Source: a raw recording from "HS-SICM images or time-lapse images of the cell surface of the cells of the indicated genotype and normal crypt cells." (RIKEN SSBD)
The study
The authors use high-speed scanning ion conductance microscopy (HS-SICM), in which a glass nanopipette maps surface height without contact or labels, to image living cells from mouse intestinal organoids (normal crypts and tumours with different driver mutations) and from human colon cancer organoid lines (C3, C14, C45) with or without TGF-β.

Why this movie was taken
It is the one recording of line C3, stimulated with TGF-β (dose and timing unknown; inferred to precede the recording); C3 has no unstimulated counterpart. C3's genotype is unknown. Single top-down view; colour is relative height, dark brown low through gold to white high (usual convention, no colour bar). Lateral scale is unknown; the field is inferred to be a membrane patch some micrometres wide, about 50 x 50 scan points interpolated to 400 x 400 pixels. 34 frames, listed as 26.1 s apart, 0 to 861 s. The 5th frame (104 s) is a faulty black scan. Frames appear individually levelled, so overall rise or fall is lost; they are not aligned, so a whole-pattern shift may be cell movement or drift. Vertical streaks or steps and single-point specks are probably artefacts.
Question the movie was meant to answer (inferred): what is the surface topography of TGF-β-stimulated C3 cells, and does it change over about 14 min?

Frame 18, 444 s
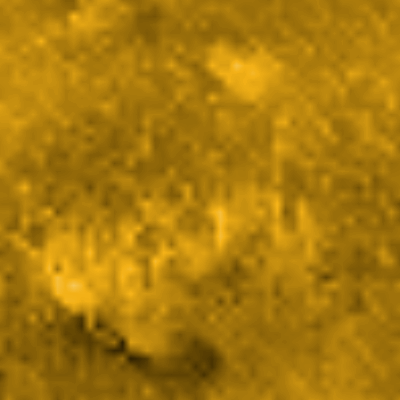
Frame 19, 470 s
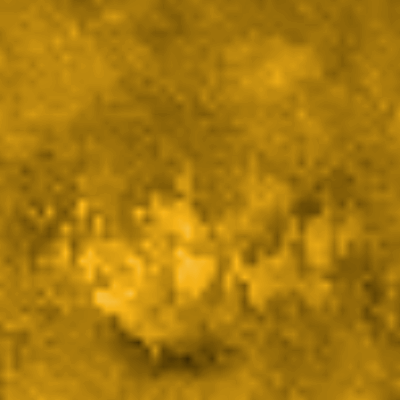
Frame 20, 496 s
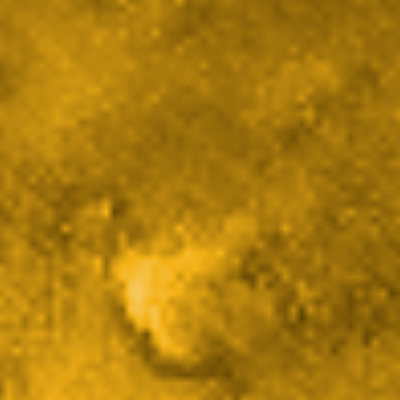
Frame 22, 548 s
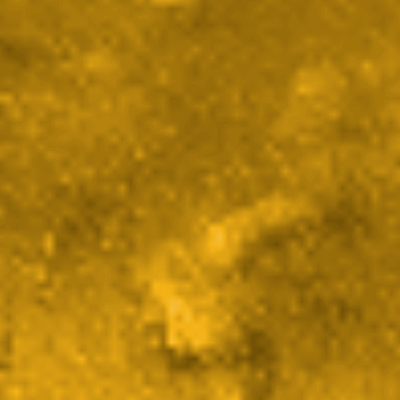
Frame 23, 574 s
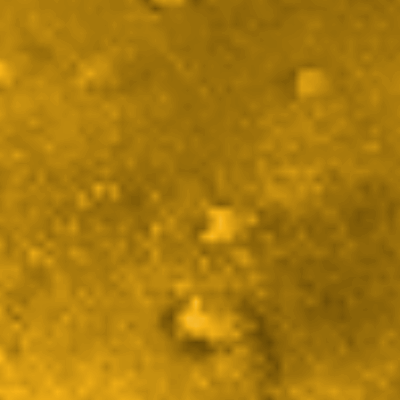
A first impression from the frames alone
One site seems to fire repeatedly and sends out folds along two crossing directions, as a cell vertex or fixed adhesion might. Seen: followed with the slide, a fold, a lobe, knobs and then a ridge occupy nearly the same place for over six minutes, with near-disappearance at 626 s. At 522-548 s the relief is forked, with a front along one diagonal and an arm along the other. At 757-783 s an oblique ridge again stands beside a raised patch on the other diagonal. Inference: the repeated forked geometry suggests a fixed organiser below, such as a junction between three cells, an adhesion or a lasting patch of actin regulators. Randomly placed ruffles would not be expected to return to one spot with similar geometry. The notes report the shared site but not the repeated forked layout. The slide was estimated by eye, and identity is weakest between 600 and 652 s.

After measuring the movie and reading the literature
One restless patch, not a proven fixed organiser
After the sideways slide is removed, bumps and folds on one patch of this cancer-cell surface stand above the quiet surface in 13 of 14 scans over about six minutes and fade once, but nothing in the single movie tests whether a cell corner or anchor lies underneath.

What cannot be tested comes first. There is one movie, one site and no marker, replicate or unstimulated C3 control, so neither a cell vertex nor an effect of TGF-beta can be examined. The claim of repeated firing rests on one dip.

The shared position is largely right. With protrusions masked, the background slides right by about two scan points per frame in frames 13-23 and more slowly later. Undoing that slide puts the 496 s lobe, 600 s apex, 652-731 s knob and 757-783 s ridge within about five to eight points of one another, against an uncertainty of one to four. The stated refutation is not met. The earlier large fold at 365-391 s lay 13-20 points away.

The site is above the quiet surface in 13 of 14 scans from 444 to 783 s, dropping to noise only at 626 s. By a stricter level that includes a quiet frame with a visible knob, only 6 of 14 pass. No co-moving location more than twelve points away exceeds 7 of 14, so this patch is the busiest, although it was picked after looking. The exact slide speed is weakly tested: rightward speeds from half to three points per frame give 12 or 13 of 14. Two to nine percent of arbitrary shifts overlap the early and late maps as well. Five other clusters also go quiet and return, making up 236 of 619 reactivated locations.

The fork is thin evidence. Two separate diagonal limbs are resolved in 2 of 15 frames, 548 and 757 s, at nearly equal angles, but with the second limb down-left at one time and down-right at the other. The up-right direction also occurs in an early ridge elsewhere, and faint down-right striping runs through the whole movie. For the organiser, a low oblique ridge leads from the site in the later half, and background relief correlates 0.30 between halves. That could be a junction, a cell-wide fold or residual ruffle; none is shown.

Levelling, interpolation and streaks are unlikely to make relief that rides with the background for 14 scans, but a single poor scan could produce the only dip.

The best account is one persistent, remodelling ruffle patch carried with the surface. The nearest paper opened, PMC4289068, reports circular dorsal ruffles re-forming at one position within minutes, and pre-formed ruffles can be re-initiated by renewed Rac1 activation (PMC8042924). What is left is one HS-SICM example. The record holds no paper text and the article was not found.

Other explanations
1. Excitable actin patch re-firing at a preferred place, as for recurring circular dorsal ruffles. About 0.17. For: place reused; reuse within minutes is known (PMC4289068). Against: one dip of about one scan; no ring, no second interval.

2. Independent ruffles falling near one another. About 0.1. For: 2-9% of shifts overlap as well; five other clusters reactivate. Against: 13 of 14 at this site and at most 7 of 14 elsewhere.

3. Fixed structural organiser (cell vertex, adhesion, lasting regulator patch). About 0.1. For: busiest co-moving location; near-equal limb angles at two times; a low oblique ridge leads from the site in the later half, with half-to-half background correlation 0.30. Against: forked in only 2 of 15 frames with different layouts; up-right direction shared with other sites; no marker; a low ridge need not be a junction.

4. Mainly artefact of scanning or processing. About 0.03. Frame levelling, interpolation and streaks cannot easily make coherent relief moving with the background over 14 scans, but they could lower or roughen one scan (such as frame 25, which makes the only dip less secure), cause the ragged look at 417-470 s, and add the diagonal grain.

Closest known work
Nearest: PMC4289068 (passages read). Same: circular dorsal ruffles re-appear at the same position, recovery as short as one minute and typically 5-6 minutes. Differs: fibroblasts, optical imaging, ring waves, confinement by nucleus and cell edge rather than a vertex. Left as new: only that one such patch is seen by HS-SICM on one TGF-beta-treated colon cancer cell surface, with a single dip.

PMC8042924 (passages read). Same: repeated Rac1 photoactivation re-initiates growth of pre-formed ruffles. Differs: RPE1 cells, imposed stimulation.

PMC7961864 (passages read). Same: SICM of live dorsal ruffles, with distortion when motion outruns the scan. Differs: osteoblasts, 68 min per image, no tracking of a site.

PMC10173786 (passages read). Lamellipodia-like protrusions at epithelial junctions. Differs: MDCK junctions; the passages read say nothing on vertices.

PMC5481797 and PMC11507850 (search openings only, not opened): circular dorsal ruffles as bistable actin fronts, and a ruffle review.

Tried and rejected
Pairwise background registration was too weak at lag 2-3 for many pairs, so velocities were pooled over windows and bootstrapped. A joint trajectory optimiser returned no output. Whole-image drift was kept only as a second estimate because it includes the site. Background drift for frames 1-13 is poorly constrained, so earlier events were not given membrane positions. My first reading of the reactivation count (619 of 1317) as evidence against the site was wrong: 383 of the 619 are the site itself. My first statement that no persistent ridge is present is withdrawn. Duplicate frames: none; closest pair is frames 3 and 4, mean difference 5.8 grey levels. Lateral and height scales are unknown, so no micrometre sizes are given.

